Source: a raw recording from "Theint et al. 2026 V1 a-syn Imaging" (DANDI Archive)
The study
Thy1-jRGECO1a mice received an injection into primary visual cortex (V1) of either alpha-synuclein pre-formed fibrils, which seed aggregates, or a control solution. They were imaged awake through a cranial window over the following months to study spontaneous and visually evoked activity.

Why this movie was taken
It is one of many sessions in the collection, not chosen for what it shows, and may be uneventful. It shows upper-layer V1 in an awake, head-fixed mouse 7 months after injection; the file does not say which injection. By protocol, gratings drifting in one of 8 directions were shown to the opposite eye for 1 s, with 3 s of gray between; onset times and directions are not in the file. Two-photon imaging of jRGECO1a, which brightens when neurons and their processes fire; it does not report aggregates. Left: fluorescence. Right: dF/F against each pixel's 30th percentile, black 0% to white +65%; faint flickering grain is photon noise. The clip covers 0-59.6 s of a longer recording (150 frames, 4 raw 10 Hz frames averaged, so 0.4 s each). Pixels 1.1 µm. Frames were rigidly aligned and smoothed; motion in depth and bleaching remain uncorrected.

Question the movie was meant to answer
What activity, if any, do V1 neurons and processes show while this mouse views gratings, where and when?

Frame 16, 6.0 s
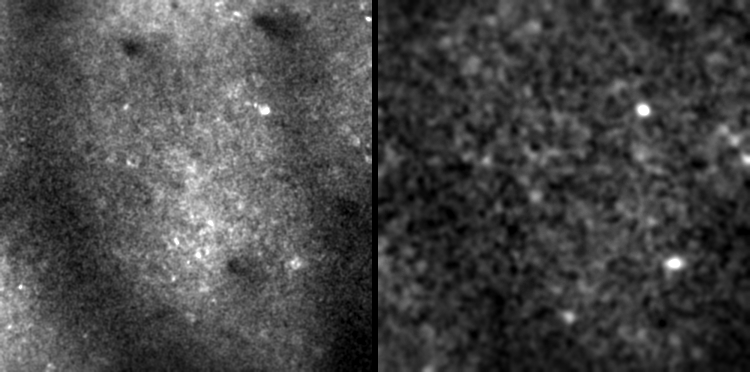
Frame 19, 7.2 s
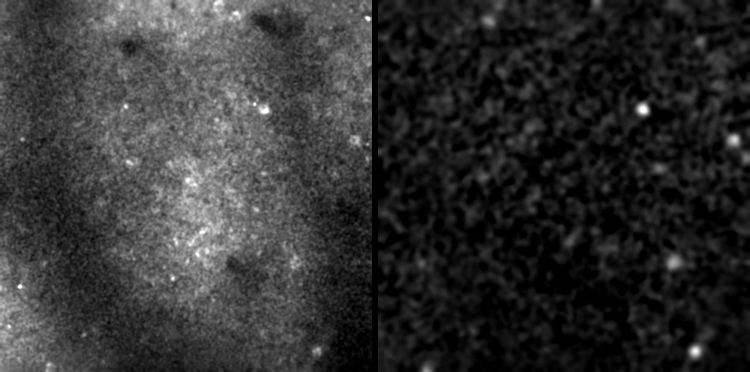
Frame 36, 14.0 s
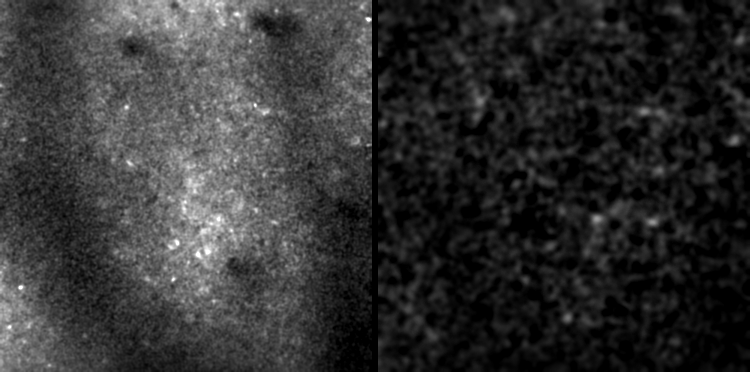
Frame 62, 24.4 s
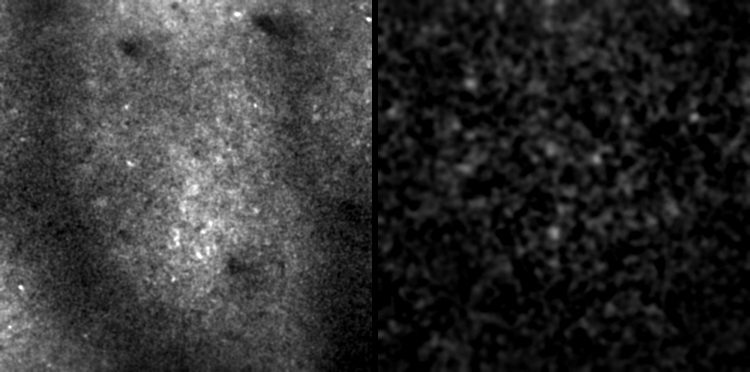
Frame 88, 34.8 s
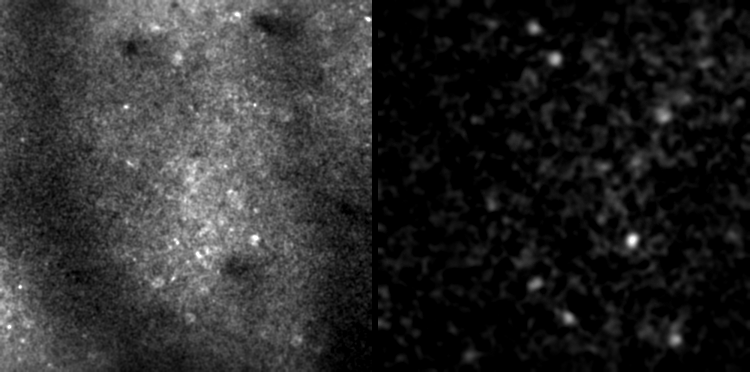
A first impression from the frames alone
A spatially scattered group of cells is recruited together repeatedly. Seen: the upper-chain, side-margin, cluster-side and lower-corner cells are active at 5.2-7.2 s, return together at 28.4-31.2 s, and the first three return at 46.4-46.8 s. The kymograph shows the upper-chain cell strong in these same epochs, with weaker or shorter events elsewhere. Known: cells sharing a preferred direction co-activate, and V1 also replays co-active groups spontaneously. Inference: the group may share a grating direction, or be a recurrent ensemble that also fires without its stimulus.

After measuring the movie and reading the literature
Scattered visual-cortex neurons brighten together more than once
While a mouse watched moving stripes, four visual-cortex neurons up to about 280 micrometres apart brightened together in two of three periods, and two of the four clearly did so in the third; one pair is more synchronised than chance predicts, which is ordinary for visual cortex, and the cause could not be tested.

What could not be tested comes first: grating times, directions, behaviour and injection are not in the file, so the cause of the co-activation is open. The four-cell group as a whole is also not secure once its selection by eye is counted (p=0.08).

Visual-cortex neurons that prefer the same moving pattern, or belong to one local network, tend to fire together. The first reader saw four scattered cells do so in three periods. In the pixels all four, 99-276 µm apart, rise together in two of the three (4.8-7.6 s and 28-31.2 s). In the third, 46.4-46.8 s, only the upper-chain and cluster-side cells are clear; the side cell is weak and the corner cell silent. A partial event at 41.6-42.8 s was missed.

The upper-cluster pair is the firm result. Its correlation, 0.71, is the highest of 16,640 pairs, and none of 300 shuffles that keep each cell's rate and 4 s phase produced any pair as strong (p=0.003). Without the two strongest epochs it drops to 0.45, still in the top 0.2%; without all three, to 0.27, top 2.1%. The corner cell's correlation vanishes without epochs 1-2 (0.10 and 0.02). The side cell is borderline. Motion and focus do not explain it. Clipping caps the upper cell's amplitude, and the excerpt has only 15 cycles.

Field brightness has a 4.0 s rhythm here and in grating movie 328, but not significantly in grating movie 123 or in three black-screen movies. I infer that it is the grating clock. Three of the four cells show the rhythm themselves. Each epoch lies within one cycle (cycles 2, 8, 12), at different delays and with changing membership, which argues against a purely fixed stimulus response. Correlated groups occur in all five other movies, black screen included. None of those shows this field, so these cells were never seen without gratings.

My best account, at about 70%, is ordinary correlated V1 activity: shared tuning mixed with shared gain or ongoing activity. Tuning and ensemble cannot be separated here.

The source paper could not be read. The nearest known result is PMC8376248, recurrent V1 ensembles in evoked and spontaneous activity; PMC11015011 adds ensembles of mixed tuning under 8-direction gratings. Nothing new in kind remains. A loose order with the corner cell late is unusual among correlated pairs (top 2-3%), but rests on three events found after the fact. The full recording with its direction sequence would decide.

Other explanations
These overlap with the best account, since causes can mix.
1. Recurrent ensemble firing without its stimulus, alone: about 15%. For: variable onset and membership; groups on black screen. Against: 4 s modulation of 3 of 4 members. These cells were never seen without gratings.
2. Arousal or running as main cause: about 15%. For: multi-second epochs. Against: template against global brightness only r=0.18. Behaviour is not in the file; untested.
3. Depth motion: about 3%. Against: unremarkable focus measure, small residual shift, separate time courses. A weak negative correlation with the focus measure (r=-0.23) counts slightly for it.
4. Choice of chance coincidences by eye: about 2% for upper-cluster (corrected p=0.003); about 30% for corner as a lasting fourth member (p=0.08 for the quad; no correlation outside epochs 1-2). Against it for the field: 65 pairs with r>0.4 against 13 expected, maximum 23.
5. Fibril-induced synchrony: untestable, injection not given.

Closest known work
Nearest: PMC8376248 (opened in passages; Pérez-Ortega et al. 2021): ensembles of co-active V1 layer 2/3 neurons in awake mice, in spontaneous and grating-evoked activity, more than in shuffles. Same: scattered cells recruited together repeatedly. Differs: 5 min sessions, one orientation, known stimulus times, GCaMP6. What is left as new here: only this mouse line and model; no new phenomenon.
PMC11015011 (opened in passages; 2024): V1 ensembles under gratings in 8 random directions, with members of the same, different, multiple or no tuning. Same: shared recruitment of mixed cells. Differs: known stimulus times, many trials, also inactivated cells.
PMC8643497 (opened in passages; 2021): fibril-seeded mice, somatosensory cortex, pairwise correlation raised during whisking but not at rest. Differs: area, striatal injection, group known.
Listed only, not opened: PMC9197391, PMC4338011, PMC6181368.

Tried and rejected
Lateral or depth motion. Global flicker: removed by local background subtraction. Cycle-boundary choice: three boundaries give the same result. Distance dependence: none strong. Tracking the cells into the same mouse's other movies: no matching field. Automatic onset dating mis-dated some events (upper epoch 1 given as 6.4 s, though it rises at 4.8-5.2 s), so its phases were not used as a test. A fixed cyclic direction order would repeat a direction every 32 s, unlike the 24 and 16 s cycle spacing; random order is possible, so nothing follows about tuning.
Processing: averaging four frames blurs order below 0.4 s but does not synchronise chosen distant cells; the percentile baseline is per pixel and my traces came from the left panel; the right panel's 65% ceiling and clipping hide amplitudes of the upper cell. Excerpting 60 of 150 s limits this to 15 cycles and could over- or under-state recurrence. None explains the upper-cluster excess over shuffles of the same processed data.

